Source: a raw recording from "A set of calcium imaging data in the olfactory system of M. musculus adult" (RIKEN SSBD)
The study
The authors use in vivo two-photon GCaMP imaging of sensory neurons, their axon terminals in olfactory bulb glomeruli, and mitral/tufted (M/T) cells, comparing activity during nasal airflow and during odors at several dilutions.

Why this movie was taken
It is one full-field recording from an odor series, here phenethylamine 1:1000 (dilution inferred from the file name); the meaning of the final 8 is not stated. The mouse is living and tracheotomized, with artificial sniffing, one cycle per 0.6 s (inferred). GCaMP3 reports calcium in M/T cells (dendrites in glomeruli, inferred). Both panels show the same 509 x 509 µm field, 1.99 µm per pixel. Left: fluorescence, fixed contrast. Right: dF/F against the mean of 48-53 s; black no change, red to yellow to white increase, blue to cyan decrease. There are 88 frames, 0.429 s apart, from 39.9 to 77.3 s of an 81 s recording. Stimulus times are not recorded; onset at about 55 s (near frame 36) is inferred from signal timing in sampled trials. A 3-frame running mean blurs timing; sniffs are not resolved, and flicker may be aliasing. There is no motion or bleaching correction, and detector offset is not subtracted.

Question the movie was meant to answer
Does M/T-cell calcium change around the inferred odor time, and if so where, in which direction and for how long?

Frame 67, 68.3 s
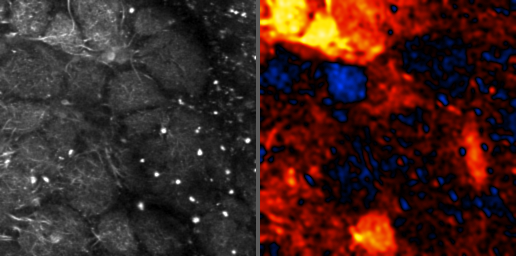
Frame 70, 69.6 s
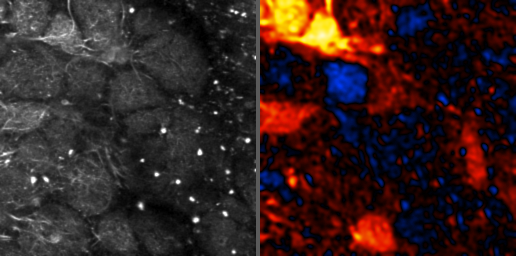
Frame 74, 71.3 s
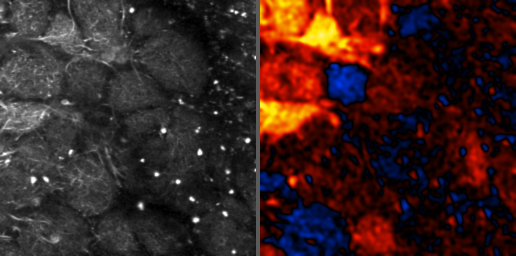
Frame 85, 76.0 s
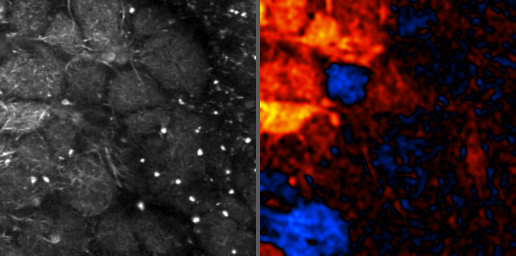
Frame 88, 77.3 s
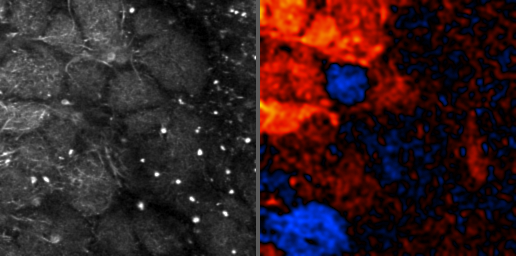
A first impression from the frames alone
Second activation after the odor response collapses, in a glomerulus that was also active before odor. This tuft responds at onset, fades during the odor period and loses most remaining calcium by 68.3 s. It then rises faintly at 69.1 s and strongly by 69.6 s, peaks near 73 s and declines slowly. It was also raised at 39.9 and 45.9 s. Notes report the same return time in two repeats, so chance activity is unlikely. An odor-off response, post-inhibitory rebound, or ongoing airflow drive unmasked as inhibition ends could each explain it.

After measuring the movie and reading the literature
Two smell-map units switch back on late
In one mouse's smell centre, one glomerulus (an input unit of the smell map) responds to an odor, falls nearly to baseline when the wider response collapses, and then lights up again until filming ends, in three of three repeats; one of the 16 other regions measured does the same more weakly, and the cause is untested.

What cannot be tested comes first. Odor duration is never changed, stimulus times are not recorded, there is no blank, and sensory input was not imaged. The reactivation is therefore seen; its link to odor end and its mechanism are inferred.

The glomerulus at the left edge does what the first reader described. It responds at onset (dF/F 1.40), declines to about 0.34, falls to 0.08 at 68.7 s and rises again to 0.96 at 73.0 s [11]. The rise stops at the glomerulus's border and shares the texture of the first response [15]. It repeats in 3 of 3 recordings with smoothed rises of 0.77, 0.79 and 0.76, against at most 0.07 before odor [30]. The recordings are independent (pixel noise uncorrelated) and their rise maps agree at r=0.96-0.97 [19]. Motion, saturation and repeated frames do not explain it [6,19]. The 3-frame running mean blurs timing by about a frame and makes the dip look shallower; it cannot create a rise lasting over 7 s.

Two corrections. Pre-odor activity is weak and does not repeat: 0.19 in the first frame of the main movie, 0.10 and 0.04 at most elsewhere [11]. And the edge glomerulus has company: the one above also reactivates, by 0.47-0.50. That makes 2 of 17 regions; most others, including strongly odor-driven ones, do not [30].

The rise starts after a collapse shared by several glomeruli at about 67.8-68.0 s, most simply odor end. I put an OFF response at 75%. The trial-to-trial timing does not support this over a late ON response: the rise is as tightly tied to onset (range 0.11 s) as to the collapse (range 0.20 s), both below one frame [30].

On mechanism, simply unmasking earlier airflow drive should not double the baseline, but a flow change at valve switching could. Rebound is possible, although the edge glomerulus never drops below its pre-odor level. I slightly favour release from inhibition as odor falls; M/T glomeruli are reported to lose response at high concentration [16,29]. The near-complete dip counts against the simple form, and returning sensory input would look the same. How much of the plateau is scattered light is unsettled: texture argues for local signal [19], the missing border step against it [15].

OFF responses are known in juxtaglomerular neurons, with the duration control [21], in mitral cells [27] and as decrement responses in M/T units [25]. What remains as new is a two-phase form in two glomeruli of one field, which the unopened source paper may already plot [4,9,13]. Vary odor duration, measure the odor, and image sensory terminals here.

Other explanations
Long-latency ON response rather than OFF: about 20%; timing from onset is as constant as timing from the collapse [30].
Given OFF, rival mechanisms:
1. Post-inhibitory rebound, about 25%. For: dip then rise; the glomerulus above goes to -0.05 to -0.12 first [30]. Against: the edge never falls below its pre-odor level, and its plateau stays about 0.3 above it [11].
2. Return of sensory-neuron input (recovery from adaptation or spike block, slow clearance), about 20%. It fits as well as release from inhibition; terminals were not imaged.
3. Airflow, about 15%. Simply unmasking the earlier drive is unlikely, since the signal reaches 0.95 above a baseline presumably taken with the same airflow (inferred). A flow change at valve switching is not excluded.
Artefact (motion, focus, scatter, display, averaging): under 3% for the late rise [6,15,19].
Spontaneous activity: under 1%; same size and time in 3 of 3 [11,30].

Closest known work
Nearest opened: PMC3578271 (passages read [21]): OFF responses in mouse juxtaglomerular neurons by two-photon calcium imaging; their latency followed stimulus duration, the test missing here. Differs: interneurons, not M/T glomerular signals.
PMC6397952 (passages read [25]): subsets of mouse M/T cells respond to concentration increments or decrements. Differs: spikes of single units per sniff, not a glomerular ON, dip, second-peak sequence.
PMC4219419 (passage read [27]): mitral cells occasionally show off-responses, citing Davison and Katz 2007 and Kato et al. 2012 (not opened).
PMC11908152 (passages read [16,29]): M/T glomeruli often fall at higher concentration, explained by inhibition in a model. Differs: no offset response in passages read.
PMC8059884 (passages read [20]): diverse glutamate dynamics onto M/T dendrites, including slow return after offset; no second rise in passages read.
PMC3610170 (passages read [24]): in awake mice sniff bursts can make apparent offset responses; here sniffing is artificial (inferred).
PMC9352350 (passage read [23]): phenylethylamine activates a selective pair of dorsal glomeruli; identity here unknown.
Left as new: the two-phase form at the level of whole M/T glomeruli, in 2 of 17 regions of one field, not found in the passages read.

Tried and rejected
Timing test of OFF against late ON: run in [30], does not separate them. My earlier lags of 1.7-1.8 s used one neighbour; with four glomeruli they are 1.55-1.75 s.
Scattered light making the 62-66 s plateau: not fully rejected. Against scatter: texture gain 0.30-0.35 against mean ratio 0.34-0.41 [19]. For scatter: the plateau has no step at the glomerulus border [15], and late texture also correlates with resting texture (0.73-0.75) [15]. This affects the first response's remnant and the depth of the dip, not the late rise.
Motion, saturation, repeated frames, copied movies: rejected [6,19].
Active before odor as a defining property: rejected, does not repeat [11].
Carry-over from an earlier stimulus: frame-1 maps resemble late maps (r 0.33, 0.56, 0.50) [15]; suggestive only.
PMC8275716: no matching passage [28].

